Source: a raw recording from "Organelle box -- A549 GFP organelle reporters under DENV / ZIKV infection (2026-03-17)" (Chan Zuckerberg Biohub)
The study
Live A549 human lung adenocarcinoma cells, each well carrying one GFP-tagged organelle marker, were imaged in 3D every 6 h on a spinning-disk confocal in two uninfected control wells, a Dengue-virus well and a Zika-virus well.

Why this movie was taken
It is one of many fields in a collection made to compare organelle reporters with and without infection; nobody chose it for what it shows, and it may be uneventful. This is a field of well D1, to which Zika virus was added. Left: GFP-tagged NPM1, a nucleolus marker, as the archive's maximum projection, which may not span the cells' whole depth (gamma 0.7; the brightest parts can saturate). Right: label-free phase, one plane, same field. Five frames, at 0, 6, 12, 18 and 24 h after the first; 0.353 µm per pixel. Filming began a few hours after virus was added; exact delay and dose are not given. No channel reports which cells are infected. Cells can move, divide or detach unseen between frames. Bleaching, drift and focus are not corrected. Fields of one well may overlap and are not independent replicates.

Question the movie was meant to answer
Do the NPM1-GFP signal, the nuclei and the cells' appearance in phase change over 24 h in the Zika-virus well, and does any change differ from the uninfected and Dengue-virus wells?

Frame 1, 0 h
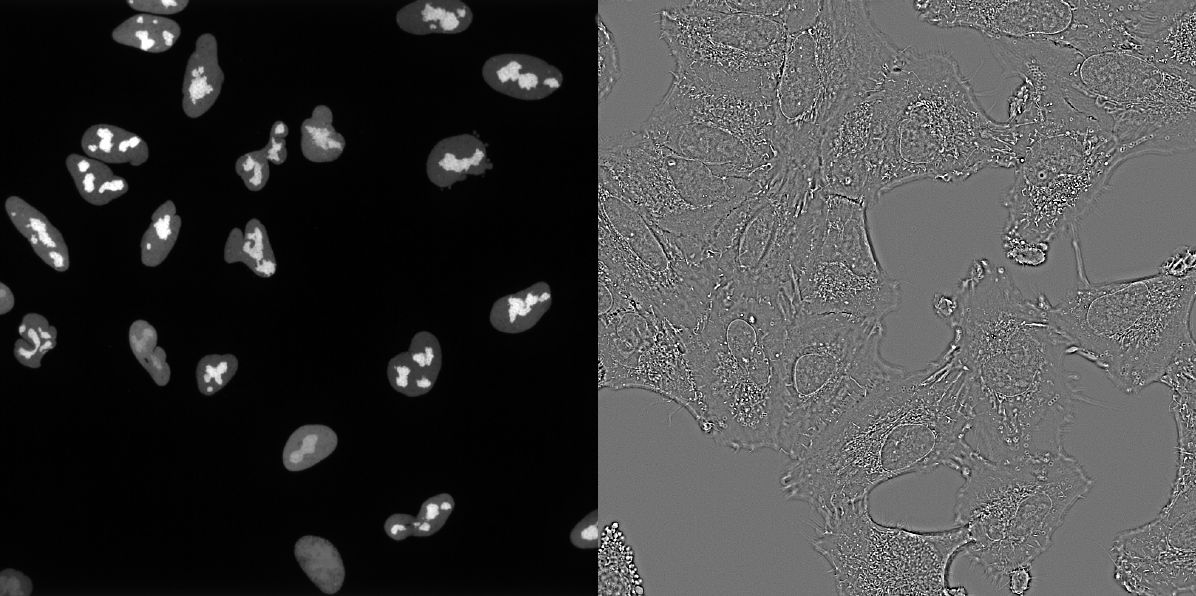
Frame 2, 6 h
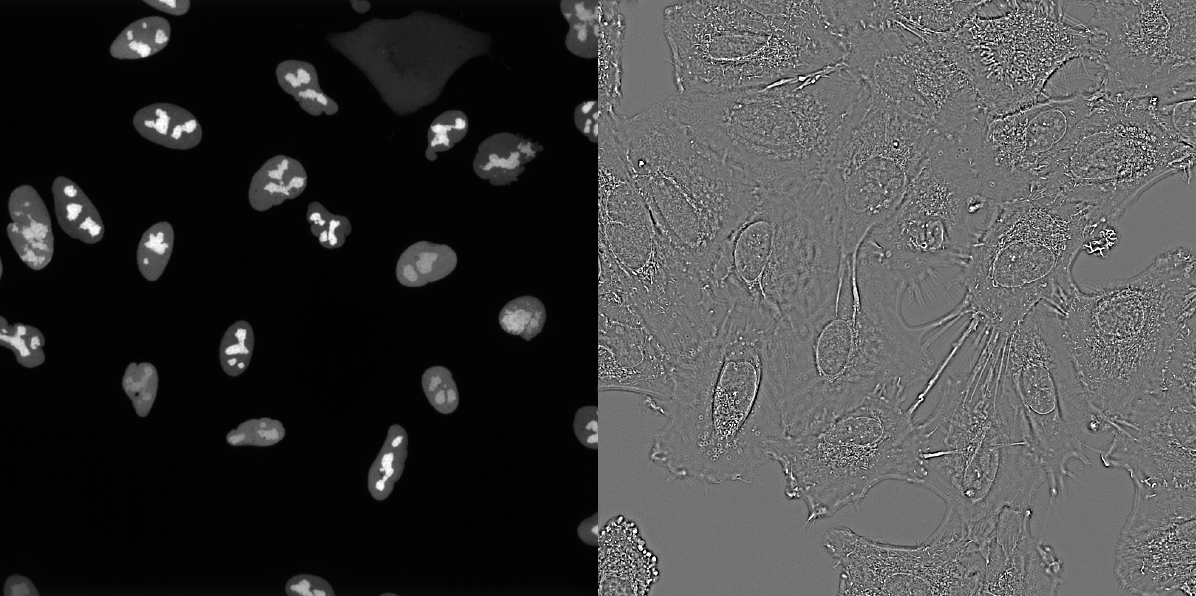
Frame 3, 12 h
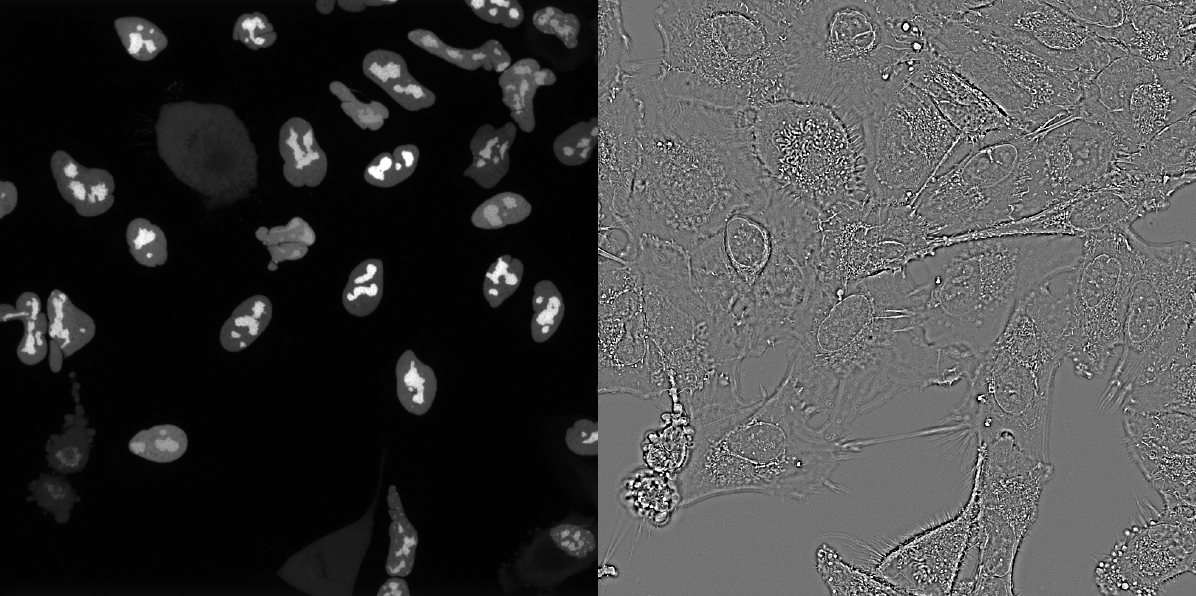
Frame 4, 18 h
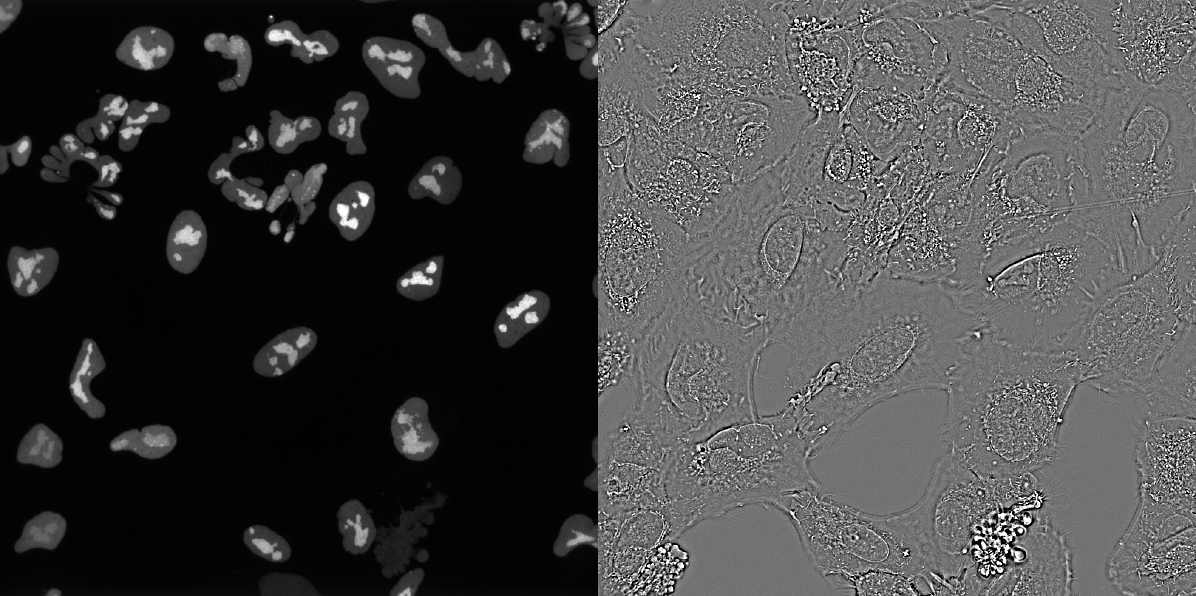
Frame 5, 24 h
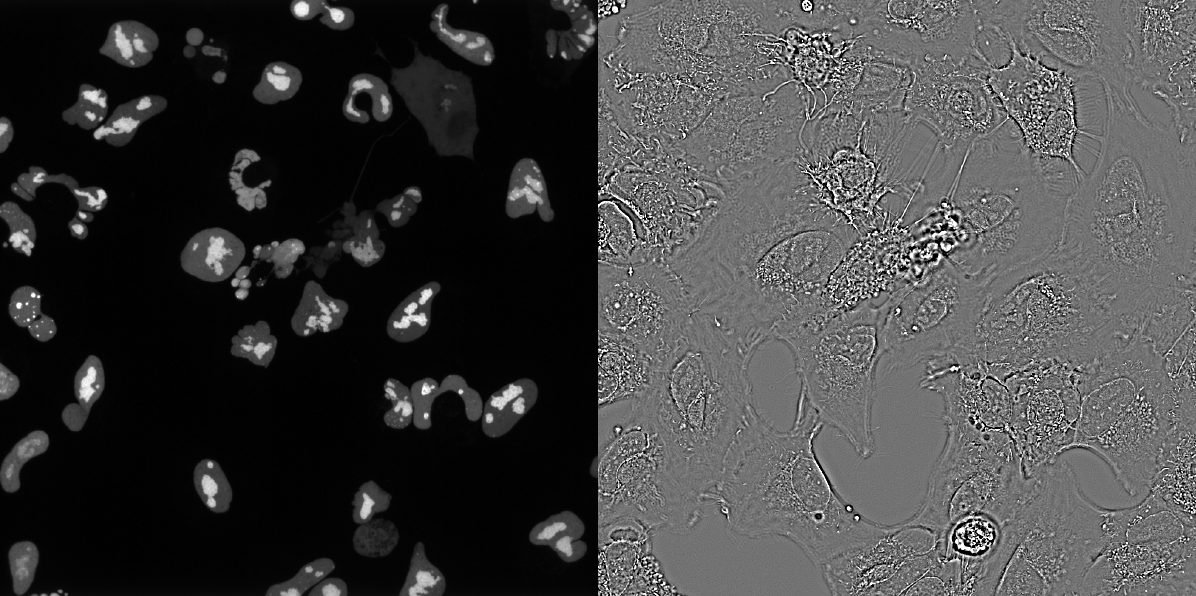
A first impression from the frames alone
Nuclei become fans of finger-like lobes around a shared cleared centre and can apparently persist for 6 h. Seen: narrow lobes, several tapering inward, sit in an arc or rosette around an NPM1-free centre. Similar clusters occupy about the same places at 24 h. Known: Zika condenses the ER beside the nucleus, which becomes concave (cited in the notes), and missegregated chromosomes can rebuild nuclear lobes around a pole. Inference: many separate petals are more than simple denting would predict, so microtubules pulling from a centrosome, or mitotic exit with unaligned chromosomes around one pole (monopolar-like), both fit. The left arc has fewer fingers and a longer thin bridge at 24 h than at 18 h, which could mean lobes fuse or reorganise, if it is the same cell.

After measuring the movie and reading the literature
Petal-shaped nuclei appear late in the Zika-virus well
Late in filming, a few lung cells in the Zika-virus well have nuclei split into finger-like petals around an empty centre; 4 of 7 appeared where a dividing-looking or leaky cell stood six hours earlier, but no marker shows that virus or faulty division is the cause, and one similar nucleus was seen without virus.

The cause of these nuclei is not tested here: nothing marks infection, DNA, centrosomes or microtubules, and frames are 6 h apart.

What is seen is real. At 18 h two nuclei are unmistakable fans and a third is a coarser arc; narrow lobes, several with their own nucleolar body, converge on a space without NPM1. In phase the space of the clearest one is filled with granular cytoplasm. Similar arcs lie near the same places at 24 h. Persistence is clear in one case, a rosette in ZIKV_5 seen at 18 and 24 h. The maximum projection may flatten lobes at different heights, so petal number is approximate; phase outlines the lobes of that rosette independently.

Nuclear area in narrow lobes starts at 0.04-0.08 everywhere and by 18-24 h reaches 0.21-0.33 in 3 of 3 Zika fields, against 0.08-0.11 in 2 uninfected fields and 0.12-0.14 in 1 Dengue field. This includes dying fragments, and solidity separates Zika from Dengue poorly. Clear fans occur in 2 of 3 Zika fields; 1 of 3 control fields has a cropped fan-like nucleus, so the form is not exclusive to the Zika well. All Zika fields share one well.

The reader offered pulling by microtubules or faulty mitotic exit. Looking back one frame, 4 of 7 fans or rings lie 13-26 px from a cell whose NPM1 was dispersed or leaking, while 19 of 106 other nuclei lie within 60 px of such a region. In ZIKV_5 a spread, dispersed cell with a faint lobed nucleus is replaced by a flower. Dispersal is usual in mitosis (established knowledge). Against this, 3 of 7 fans had no precursor, among them the left fan, which replaced an ordinary notched nucleus; 4 of 8 dispersed or leaky Zika cells did not precede fans; one precursor is only a faint halo; and the comparison was devised after looking. None of 11 control regions preceded a fan, though one preceded a multilobed clump.

The nearest paper shows Zika's centrosome-centred toroidal compartment making the nucleus bean-like by 24 h, but with apparently normal mitoses. Others show vesicles gathering at the microtubule centre in A549, multipolar spindles, and lobulated nuclei after faulty telophase without virus. Petals were in none of the passages read. My best account is abnormal mitotic exit for some fans, with lobes set around a centrosome and perhaps a viral compartment, about 45%; interphase denting is close behind at 33%. No paper accompanies the record.

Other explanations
1. Interphase denting or pulling: compartment and microtubule forces fold an existing nucleus (about 33%). For: 3 of 7 fans without a precursor; ZIKV_5 nuclei at 12 h already show buds near the later rosette; late rise of narrow lobes in 3 of 3 Zika fields; published bean-like nuclei beside a centrosome-centred viroplasm. Against: 4 of 7 follow dispersal or halo.
2. Virus-independent abnormal mitosis of this reporter line or well (about 14%). For: one uninfected fan-like nucleus and one uninfected dispersed cell giving a multilobed clump; a single Zika well. Against: narrow-lobe fraction stays 0.08-0.11 late in 2 uninfected fields.
3. Apoptotic fragmentation (about 6%; likely for the ZIKV_7 ring and some bright fragments). Against for the clear fans: nucleoli kept, and 1 rosette persists 6 h.
4. Overlap or projection (about 2%). Against: lobes converge on one centre and phase outlines them.
A monopolar spindle is a special case of the best account and is untested.

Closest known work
Nearest: PMC8699624 (opened, passages). Zika in SNB19 builds a toroidal viroplasm around the centrosome by 24 h and the nucleus becomes concave, bean-like; DENV is slower (48 h). Same: late timing, centred space, weaker Dengue effect. Differs: bean, not petals; the few mitoses seen looked bipolar and normal, which speaks against the mitotic route. Left as new: multi-petal shape, and its appearance after NPM1 dispersal in 4 of 7 cases.
PMC4350100 (opened): YB-1 loss gives lobulated nuclei through faulty envelope reassembly at telophase, reduced by nocodazole; cites paclitaxel doing likewise. Same kind of route, no virus.
PMC13517270 (opened): toroidal compartment with centrosome at the core, consistently toroidal only with strain MR766; no petal nuclei in passages read.
PMC13288479 (opened): in A549, Zika vesicles cluster at the microtubule centre with cages; searched words such as lobed and concave gave no match.
PMC5303270 (opened): Zika and Dengue raise centriolar foci, Zika multipolar spindles, in HeLa; lobed interphase nuclei not in passages read.
PMC5180086 (not opened, abstract only): Zika mitosis abnormalities in neural progenitors.
PMC7381349, PMC10766649 (opened): organelle and cytoskeleton remodelling; no petal nuclei in passages read.

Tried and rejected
Automatic lobe counting as a fan detector: false calls on a dispersed cell and merged neighbours, and inflated counts for the left fan and central arc, so replaced by the narrow-lobe area fraction plus visual check. Solidity as discriminator: overlaps between Zika and Dengue. Phase correlation for drift: meaningless lags. Apoptosis, overlap and saturation disfavoured for the clear fans. Fusion of fingers in the left arc between 18 and 24 h: untestable at 6 h spacing. In my first draft I gave 17 of 106 neighbouring nuclei; the sum of a check is 19 of 106. One search was lost to the limit.

